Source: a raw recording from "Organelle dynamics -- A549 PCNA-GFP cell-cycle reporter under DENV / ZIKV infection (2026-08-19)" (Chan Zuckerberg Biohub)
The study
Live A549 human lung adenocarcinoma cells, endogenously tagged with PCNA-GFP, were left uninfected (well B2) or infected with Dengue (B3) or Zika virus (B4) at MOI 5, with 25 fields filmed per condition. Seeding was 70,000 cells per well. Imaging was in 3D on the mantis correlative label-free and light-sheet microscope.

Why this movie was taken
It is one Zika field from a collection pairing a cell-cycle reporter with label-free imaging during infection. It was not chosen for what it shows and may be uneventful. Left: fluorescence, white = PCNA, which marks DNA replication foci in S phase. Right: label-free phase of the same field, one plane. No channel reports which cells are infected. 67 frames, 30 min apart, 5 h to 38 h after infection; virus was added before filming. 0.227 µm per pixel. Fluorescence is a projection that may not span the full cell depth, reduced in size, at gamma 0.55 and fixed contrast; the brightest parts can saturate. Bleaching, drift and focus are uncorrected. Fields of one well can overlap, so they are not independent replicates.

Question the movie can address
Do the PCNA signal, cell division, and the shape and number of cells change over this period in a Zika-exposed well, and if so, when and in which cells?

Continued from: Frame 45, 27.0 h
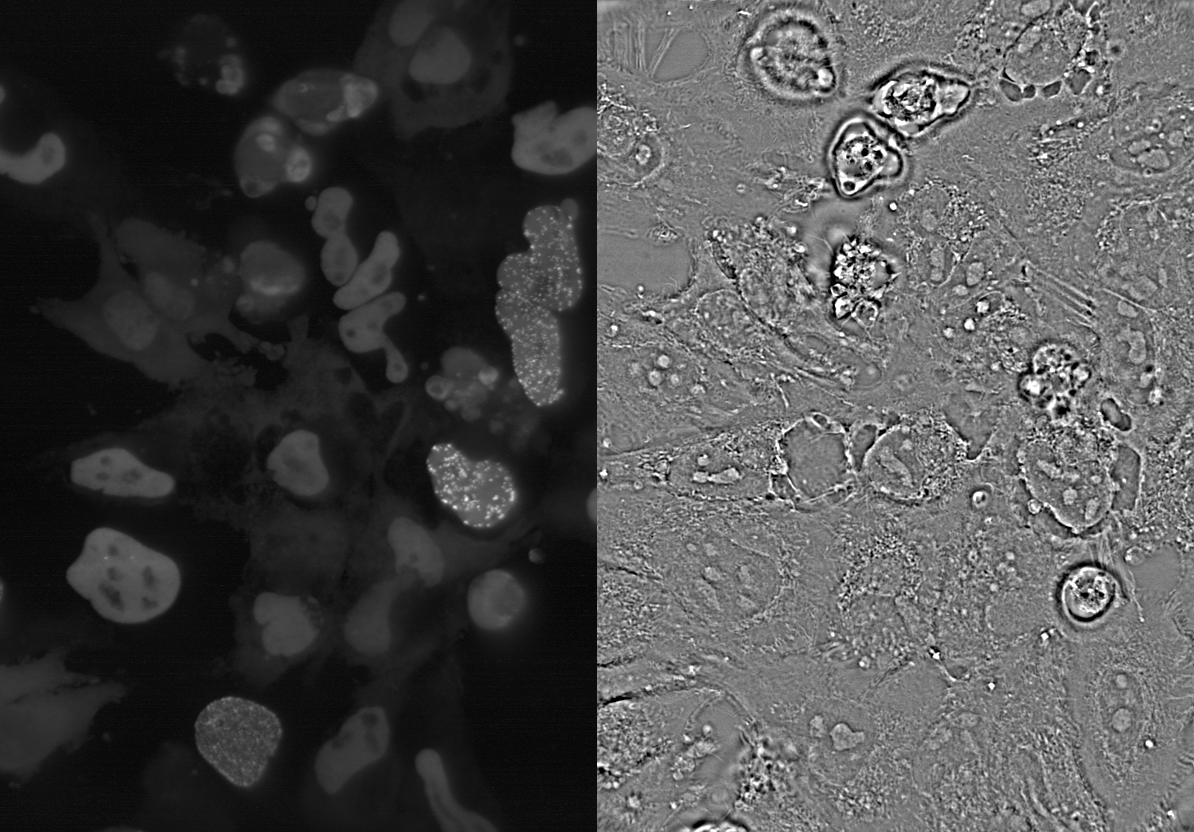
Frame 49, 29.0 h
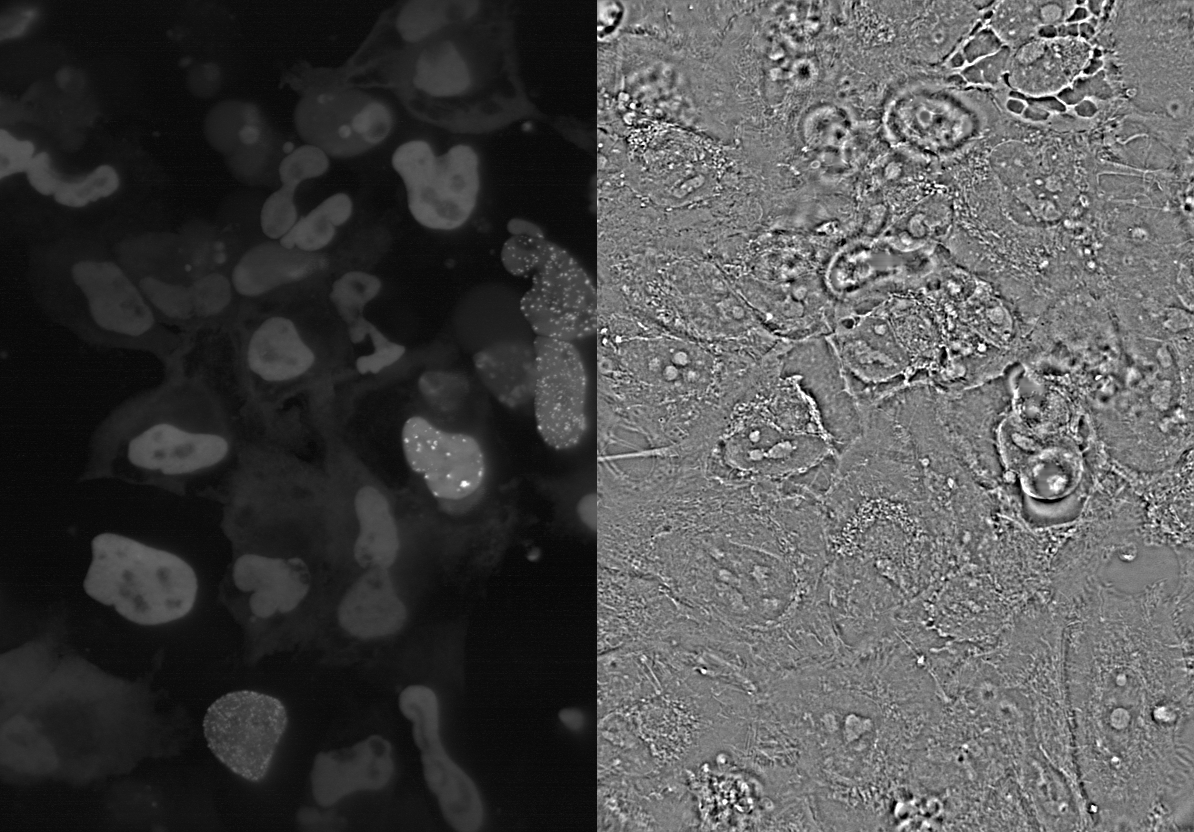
Replication finishes in two cells, with no clear new death or mitosis, so the recent run of deaths pauses here. In the nucleus right of centre, which entered S phase at 8 h, clamps gather into fewer, larger foci by 28–28.5 h, and about ten remain at 29 h, as the last late-replicating DNA is copied about 21 h later. The lower-left nucleus loses its last foci and enters G2. The paired nuclei stay finely focal, still without a late-S pattern, as expected if replication is slow.

The blebbing neighbour becomes smooth and round by 27.5 h, then elongates by 29 h with diffuse rather than fragmented PCNA. It does not respread or show a clear nucleus, so its survival is unsettled. The top dying sisters' PCNA fades, probably as dead cells lose protein or lift away.

In the lower lobed nucleus, a narrow neck now links the body to a branched end, from cytoskeletal pulling or early fragmentation. Clear compartments grow around the top cell's margin. They may be vacuoles, which Zika induces from the ER in some cells (PMC6971992), or gaps left by edge retraction; similar spaces near the centre disappear, which favours gaps.

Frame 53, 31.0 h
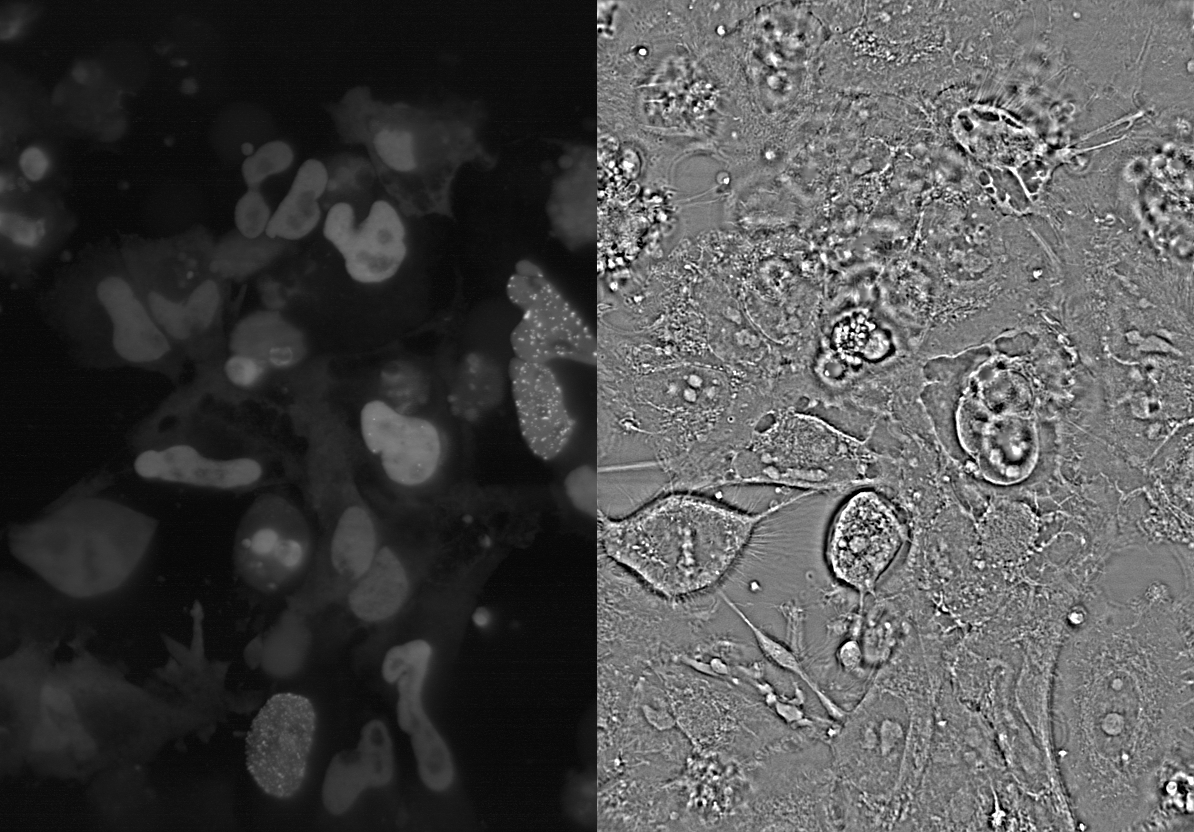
Cell death resumes after only a short lull, mainly among cells outside S phase. Two central cells with diffuse PCNA follow similar courses. The lower one fills with vesicles by 30 h, and the upper still has an intact nucleus then. By 30.5 h both are blebbing and their PCNA has collapsed into bright bodies, and by 31 h they are compact and refractile, strongly suggesting apoptosis. The adjoining cells at the left edge reach a similar state. The lobed nucleus with the narrow neck is lost by 29.5 h, perhaps by collapse, with small rounded bodies nearby. Zika's role remains untested.

Beside these deaths, the lower-left G2 nucleus breaks down by 30.5 h. By 31 h its cell is rounding on retraction fibres, with a central bar in phase that fits a metaphase plate. The nucleus right of centre loses nearly all its last foci, approaching G2, while the paired nuclei stay focal with slightly coarser spots. The top cell contracts around its clear compartments, further favouring gaps from edge retraction.

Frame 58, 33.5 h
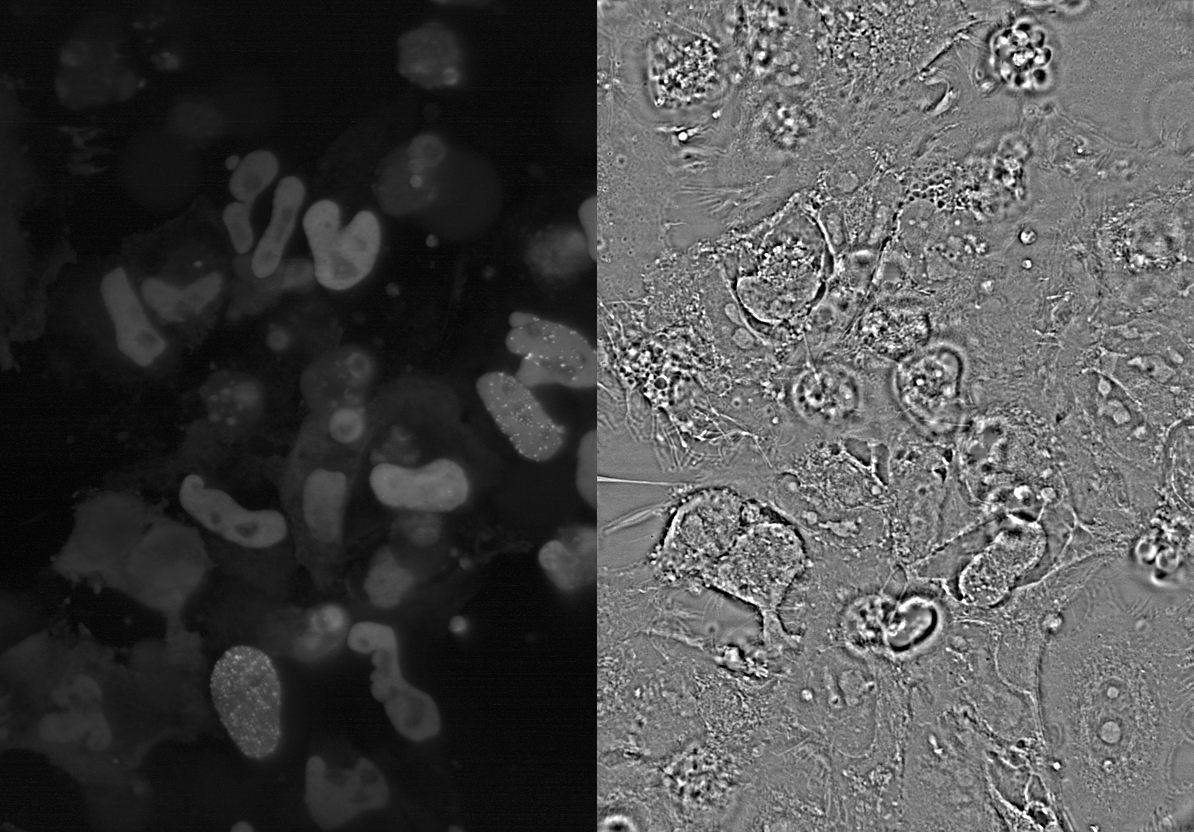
Mitosis has slowed in one cell. The lower-left cell, whose envelope broke down by 30.5 h, stays round through 32.5 h, with a narrow PCNA-poor band at 32 h that fits a metaphase plate. It cleaves into two blebbing lobes by 33 h, and by 33.5 h these flatten while still adjoining, each with a dim centre and no clear nuclear re-import. That is roughly 2–2.5 h, the longest division so far, perhaps from a longer checkpoint delay, but one cell is no trend.

The top cell, shrinking around its clear compartments, collapses by 31.5 h. Its nucleus is lost and it becomes a refractile vesicle cluster, so the edge retraction probably preceded death. The two dying central cells never respread. Beside them, one of two adjoining dim nuclei shrinks and turns angular as its cell contracts, perhaps an early sign of death.

The paired nuclei keep fewer, sparser foci over more diffuse PCNA, 24 h after entering S phase, so they are now slower than any complete S phase followed in uninfected cells. The nucleus right of centre retains only tiny foci and has not entered mitosis.

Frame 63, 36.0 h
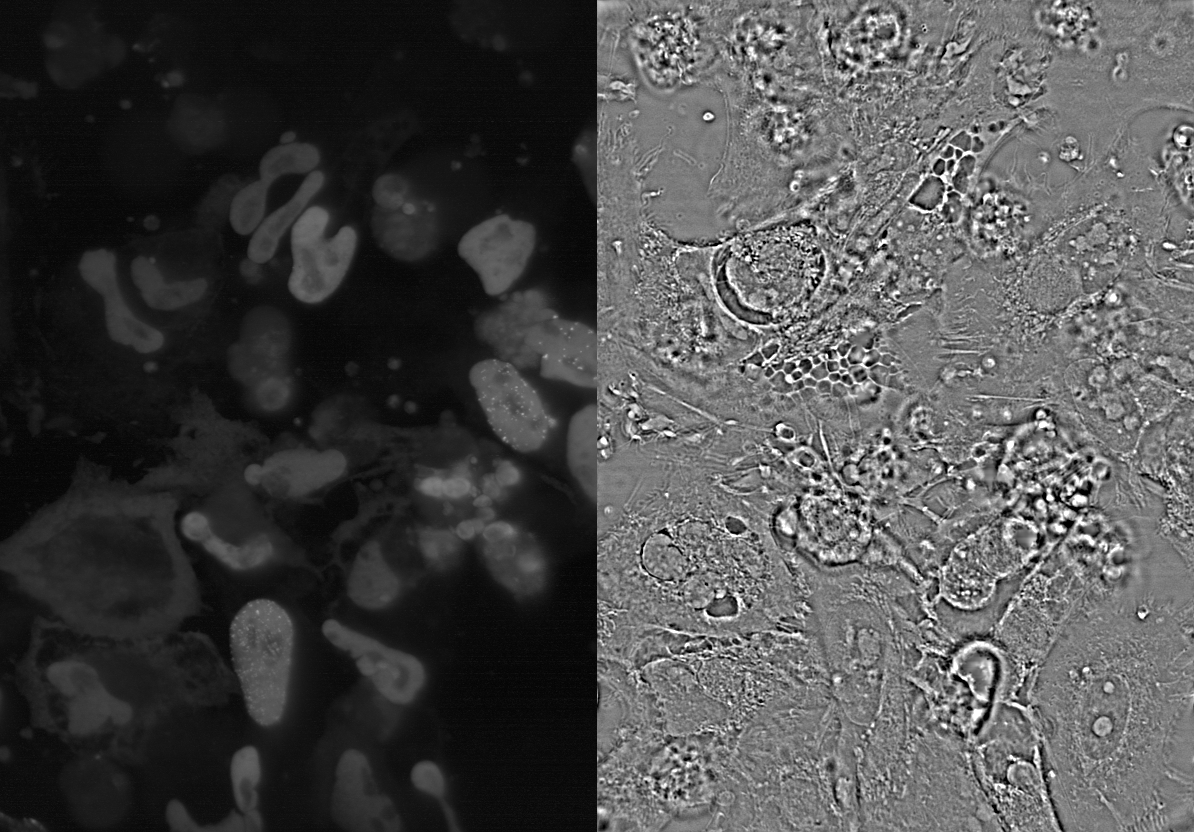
Death now takes a cell that had just finished replicating, and the latest division probably fails. The nucleus right of centre, nearing G2 without ever entering mitosis after about 22 h with foci, bends at 34.5 h. By 35 h its PCNA breaks into bright bodies amid refractile vesicles, strongly suggesting apoptosis. The elongated nucleus to its left is drawn into two lobes by 34.5–35.5 h, then shortens as its cell contracts at 36 h; its fate is not yet clear.

At lower left, the two mitotic lobes become one flat outline by 34.5–35 h, with rounded profiles inside in phase. Furrow regression into a binucleate cell is likeliest. PCNA stays mainly cytoplasmic around a dim centre about 3 h after cleavage, suggesting defective envelope rebuilding or import.

Above these, a crescent-shaped nucleus wraps around a rounded, granular body in phase, as if something in the cytoplasm pushes it aside. A virus-induced ER compartment is one candidate, an engulfed dead cell another. Honeycomb compartments expand in two upper cells; vacuoles or retraction gaps are possible. The paired nuclei remain focal. Zika's role remains untested.

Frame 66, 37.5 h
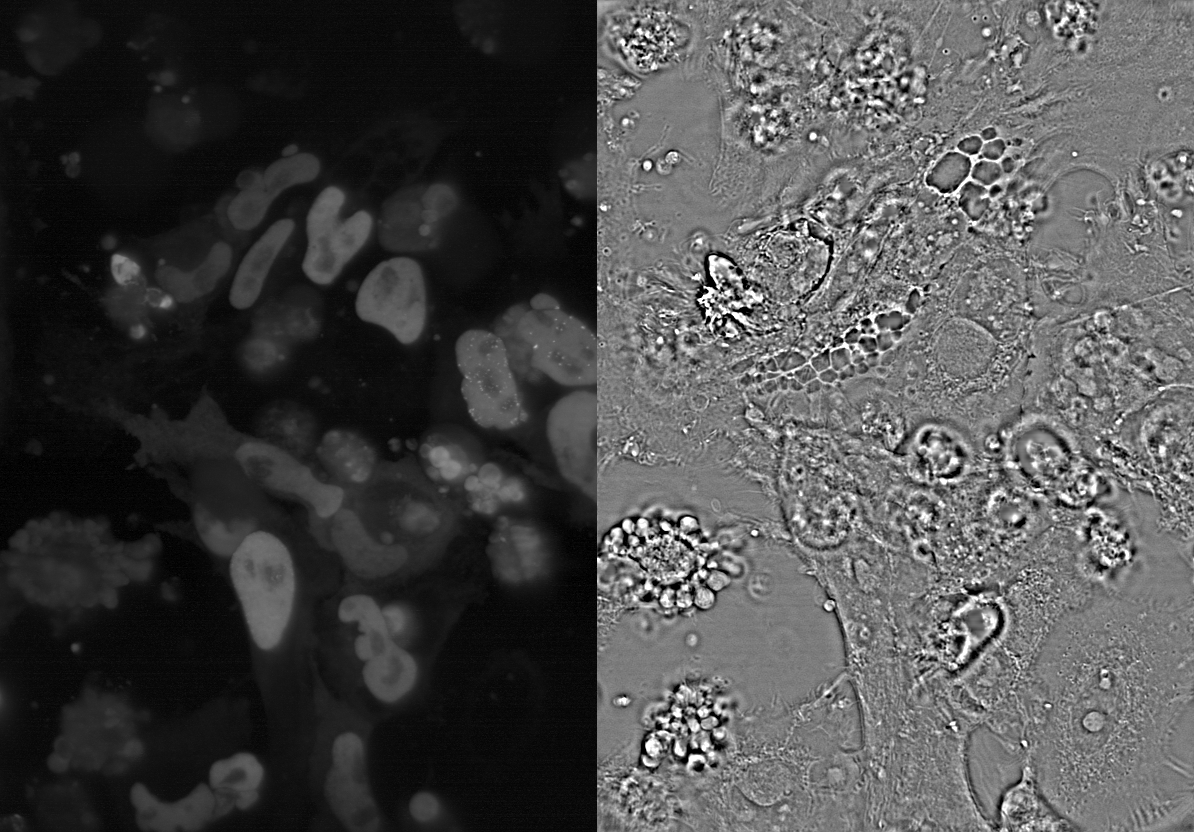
Three cells die in quick succession, so death accelerates again at the end of the movie. The failed-division cell at lower left is still spread at 37 h with cytoplasmic PCNA, then collapses by 37.5 h into a refractile, blebbing rosette. Apoptosis after defective mitosis is plausible. The cell below it goes first, intact at 36.5 h but blebbing by 37 h, and their retraction opens a gap. At upper left, an elongated nucleus shrinks and distorts by 36.5 h, and its PCNA breaks into bright bodies by 37 h.

The lower teardrop-shaped nucleus loses nearly all its foci by 37.5 h, consistent with clamp unloading and S-phase exit about 23 h after it became focal at 14 h. The paired right-hand nuclei stay focal 28 h after S entry. The contracted cell left of the central debris appears to respread, so its contraction was probably not death.

In the upper honeycombed cell, compartments become larger, which could be vacuole fusion or widening retraction gaps. Zika's role remains untested.

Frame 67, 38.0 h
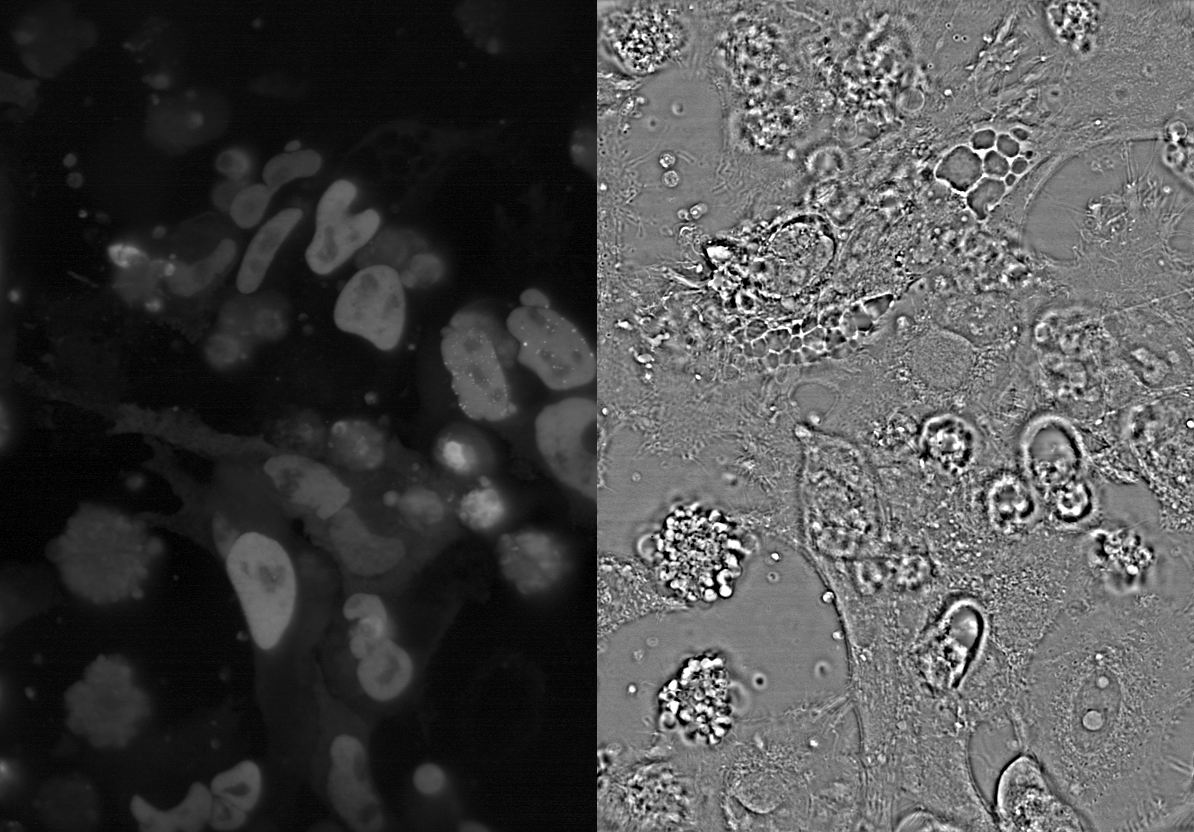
The newest dying cells complete their collapse, while the surviving nuclei change little. At lower left, the failed-division cell and the cell below it pull in their blebs and become compact, refractile balls; neither respreads, supporting death. Their PCNA stays spread through each body, unlike the bright nuclear fragments of earlier deaths, perhaps because at least the failed-division cell never fully re-imported it. In the central remains, separate PCNA bodies draw together into rounder masses, as dead cells compact.

The right-hand pair keeps fine foci, so these nuclei either still replicate DNA or have failed to release their clamps. The others are mostly diffuse, and no new mitosis is visible. One bent upper nucleus narrows at its waist, either from constriction or because two overlapping nuclei are separating. In the honeycombed cell, some compartments give way to fewer, larger ones, slightly favouring vacuole fusion.

Overall, regular cycling gave way to repeated deaths from about 18.5 h, with few late divisions. Two uninfected fields filmed over the same period accumulate no dead remains and keep starting S phase, so the deaths go with the exposed well. Which cells are infected, and whether Zika acts on them directly, needs an infection marker.

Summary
PCNA-GFP reports each A549 cell's replication: PCNA spreads through the nucleus in G1 and G2, forms foci at replication forks in S phase, and fills the cell when the nuclear envelope breaks down. From 5 to about 16 h these cells cycle asynchronously. Several enter S phase (6.5–14 h), spend about 1.5–4 h in G2, and usually divide within about an hour of envelope breakdown. Divisions continue at 18–22 h and 26.5 h. Two early divisions (5 and 8.5 h) probably each leave two nuclei on one side and an anucleate fragment, which spreads and contracts about 10 h later.

From 18.5 h interphase cells begin to die: they bleb, their PCNA usually collapses into bright bodies, and they become refractile remains, consistent with apoptosis. Deaths recur at 21.5–27 h, 30.5–31.5 h and 35–37.5 h. A cell entering mitosis at 30.5 h splits slowly, probably fails cytokinesis, and collapses by 37.5 h. By 38 h dead cells and open substrate separate the survivors, and few nuclei retain foci.

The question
Largely answered for this field; cause only partly. The share of measured nuclei with foci is about 45% at 5–11.5 h, 58% at 12–18.5 h, 30% at 19–25.5 h, 16% at 26–32.5 h and 12% at 33–38 h. No nucleus is seen entering S phase after 14 h. Divisions are frequent to 22 h, then rare: 26.5 h, and the probable failure after 30.5 h. Flat cells fill much of the initial gap by 29 h; rounded remains and bare substrate are prominent by 38 h. Deaths mainly affect cells with diffuse PCNA, plus one S-phase cell at 24 h. Early divisions add cells and later deaths remove them, but migration prevents an exact count.

In two uninfected fields, cells keep entering S phase from 18.5 h to about 37 h, divide as late as 36.5 h, and leave no accumulating remains. Two other Zika fields, which may overlap this one, show similar late death. Death therefore goes with the exposed well, in one well per condition; late loss of S phase is less uniform between fields. Density differs between fields, and without an infection marker no single death can be assigned to Zika.

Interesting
1. Some S phases are very long. The right-hand pair keeps foci from 9.5 h to the end (over 28 h), and two other nuclei for 22–23 h (8 to about 30 h; 14 to 37 h), against about 12 h in two nuclei here and roughly 14–20 h in uninfected fields. Replication stress or clamps retained on DNA could explain it. Confidence is high for persistence, low for cause or a link to Zika, given so few nuclei. Pulse with EdU, and stain γH2AX, RPA and viral antigen.

2. Nuclei become lobed, bent or crescent-shaped, and some lie against a rounded, PCNA-poor, granular zone (top daughters, 16.5–23.5 h; an upper cell, 28–38 h). Flaviviruses concentrate ER into perinuclear replication compartments in other cells (PMC10754076), and Zika gives multilobed nuclei in neural progenitors through faulty mitosis (PMC9093132). Crowding or lamina weakness could also contribute, and some uninfected nuclei are lobed too. The shapes are clear; the cause is not. Image an ER marker, lamin and double-stranded RNA, and score nuclear shape in all wells.

3. Clear honeycomb compartments surround cells at 29 and 38 h. The earlier cell later died, and its compartments looked more like retraction gaps; late merging slightly favours vacuoles. Zika induces ER-derived vacuoles and paraptosis-like death in some cells (PMC6971992). Confidence is low for either reading. Combine ER and plasma-membrane markers, a fluid-phase dye and viral-antigen staining, with uninfected controls.

